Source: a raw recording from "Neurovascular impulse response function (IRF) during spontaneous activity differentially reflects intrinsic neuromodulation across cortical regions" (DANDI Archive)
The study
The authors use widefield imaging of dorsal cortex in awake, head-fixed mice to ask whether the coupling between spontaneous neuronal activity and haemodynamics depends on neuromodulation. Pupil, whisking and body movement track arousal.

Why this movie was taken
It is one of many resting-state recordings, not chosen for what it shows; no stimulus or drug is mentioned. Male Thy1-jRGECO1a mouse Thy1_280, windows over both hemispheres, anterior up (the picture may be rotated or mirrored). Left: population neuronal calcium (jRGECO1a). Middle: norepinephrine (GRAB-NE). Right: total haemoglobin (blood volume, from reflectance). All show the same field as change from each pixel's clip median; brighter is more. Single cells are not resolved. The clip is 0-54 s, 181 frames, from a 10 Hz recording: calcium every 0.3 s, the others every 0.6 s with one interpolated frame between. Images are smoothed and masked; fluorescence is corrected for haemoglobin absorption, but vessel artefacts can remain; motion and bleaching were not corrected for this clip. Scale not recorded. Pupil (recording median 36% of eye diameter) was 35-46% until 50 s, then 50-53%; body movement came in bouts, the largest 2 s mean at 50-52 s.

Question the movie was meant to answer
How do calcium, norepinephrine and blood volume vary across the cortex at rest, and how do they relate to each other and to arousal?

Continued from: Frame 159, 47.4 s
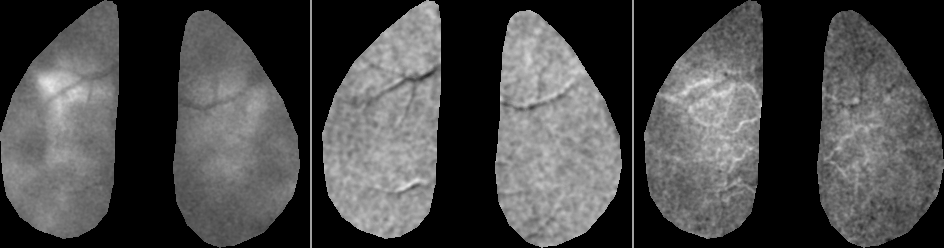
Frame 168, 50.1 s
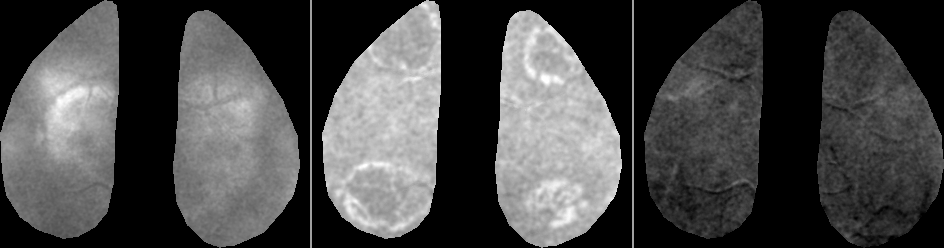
Blood volume drops while sensorimotor neurons keep firing. The left anterolateral focus fades by 48.0 s, then a left central arc and right anterior-to-central cortex reactivate by 48.6 s. The arc persists and brightens by 50.1 s, as body movement stays well above its usual level.

Blood recedes slightly by 48.0 s and drops steeply by 48.6 s. Norepinephrine has been raised by about 1% since 47.4 s and adds only about 0.3% during that step, climbing clearly only after 49.8 s. Constriction from the earlier rise could contribute, but no matching norepinephrine step starts the loss; fading of the previous local response and a systemic change are as likely. About a second after the arc reignites, central blood recovers only slightly. A left anterolateral patch, with its winding vessel fading, keeps more than its surroundings and posterior cortex loses most, so the regional pattern of coupling survives on a lower overall level.

The pupil is enlarging and movement is about to peak, so rising arousal probably joins these changes. The curved rims, bright here as blood is low, are probably blood-absorption residue, so incomplete haemoglobin correction could exaggerate the apparent opposition.

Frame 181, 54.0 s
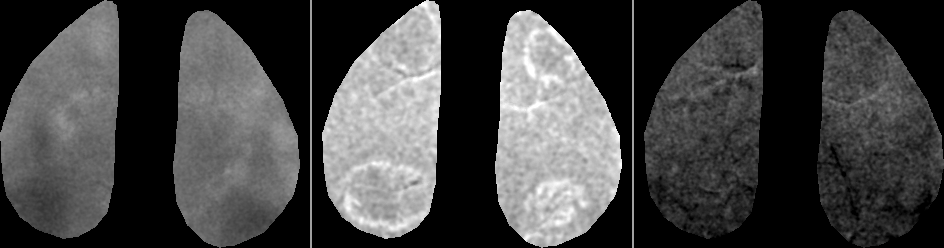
The cortex ends the clip aroused, with blood volume low although sensorimotor neurons keep firing for seconds. The left central arc weakens by 50.7 s, but both hemispheres then fire a further strong burst at 51.9 s, from frontal to posterior cortex, during the largest movement bout. Activity fades to a broad moderate level, and by 54.0 s a left central remnant survives while posterior cortex is depressed on both sides.

Blood volume does not rise after this burst; it stays about 0.9 µM below its clip median. Yet it is least low in anterolateral and central cortex, where neurons are most active, and lowest in posterior cortex, so local coupling probably persists on top of a lowered global level.

Norepinephrine stays broadly high with the enlarged pupil, which supports the arousal suggested at 50.1 s. Sustained constriction could hold blood down. However, in another mouse carrying a mutant sensor that cannot respond to norepinephrine, the signal rose about 1.1% during similar pupil enlargement, against 1.7% here, so part of this rise may not be norepinephrine. Systemic effects also remain possible. The norepinephrine dip at 52.8 s coincides with paired vessel edges in all three signals, so it is probably motion, and blood does not recover with it.

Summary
Dorsal cortex couples three systems: excitatory neurons fire in regional networks, locus coeruleus axons release norepinephrine diffusely, and vessels adjust blood volume. Calcium shifted between mostly bilateral patterns. Sensorimotor cortex burst at 7.2-9.0, 15.3-18.3, 33.6-34.2, 43.5, 46.5 and 51.9 s and fell silent centrally at 13.8, 29.7-31.5 and 36-41 s. These states followed behaviour closely: central calcium and body movement rose and fell together (correlation about 0.83 in 2 s means), and the silences fell mostly in the stillest periods. Such fidgeting is a known driver of spontaneous neural and vascular signals (PMC8802326).

Blood volume mostly rose and fell across both hemispheres together, with local responses superimposed. It favoured left sensorimotor cortex at 8.4 and 47.4 s, posterior and medial cortex at 16.2 s, and left posterior cortex at 25.8 s, about one to one and a half seconds after those neurons became active. Some refills, at 13.8 and 30.0-31.2 s, preceded broad neuronal activity.

Norepinephrine varied broadly. Its sharpest swings (22.2, 31.2-32.4, 41.4 s) were probably largely artefact. It was raised from about 46.8 s, blood fell steeply at 48.6 s, and blood stayed low to 54.0 s while central neurons kept firing, the pupil enlarged and movement peaked.

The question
The movie answers partly. Calcium is regional and tracks movement, norepinephrine is nearly uniform, and blood volume is a mixture. Once the shared signal is removed, regional blood follows regional calcium with a lag of about 0.9 s (correlation about 0.66), and this holds through the aroused ending. Calcium alone does not predict the global level: the bursts at 18.3, 43.5 and 48.6-51.9 s brought little filling, and in the last 5 s blood was about 1.5 µM below what the earlier calcium-blood relation predicts, a larger sustained departure than any before.

Opposition between norepinephrine and blood is weak before that ending: at the same instant they are uncorrelated, and norepinephrine leads lower blood by about two seconds only loosely (correlation about -0.3). Both were high at 8.4-9.0 and 16.2 s and moved together at 41.4-42.0 s. The ending fits arousal-linked constriction, but a control mouse with a sensor blind to norepinephrine gave about two thirds of the same late rise during similar arousal, and in two other mice pupil dilation came with more blood. One episode, with motion and imperfect haemoglobin correction, cannot establish cause or show that norepinephrine changes coupling strength.

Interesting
1. Sensorimotor bursts and silences share a shape, most clearly on the left. The left zone that fired at 9.0 s was depressed by 10.5 s, and much the same arc was silent at 40.2 s and firing at 42.0 s. One network may switch with movement and rest. The pattern is fairly sure, the mechanism not. Test by recording layer-resolved spiking and interneurons during movement while silencing thalamus.

2. Arousal lowered overall blood volume at the end without erasing its regional pattern. A global influence (norepinephrine, blood pressure or breathing) may add to local coupling rather than weaken it. One episode only, so moderately unsure. Test over many arousal events with the mutant sensor, pressure recordings and local adrenergic blockade.

3. Blood refilled nearly uniformly before broad calcium activity at 13.8 and 30.0-31.2 s. Vasomotion, blood pressure, breathing or unlabelled neurons could drive it. The order is fairly sure, the cause unknown. Test with pressure and respiration recordings, arteriole diameters, and local synaptic blockade.

4. Activity passed from central to lateral cortex at 22.2-22.8 and 33.6-35.1 s, but across the clip the two regions mostly fired together, so a travelling wave is unsure. Test with faster imaging aligned to limb and whisker video.

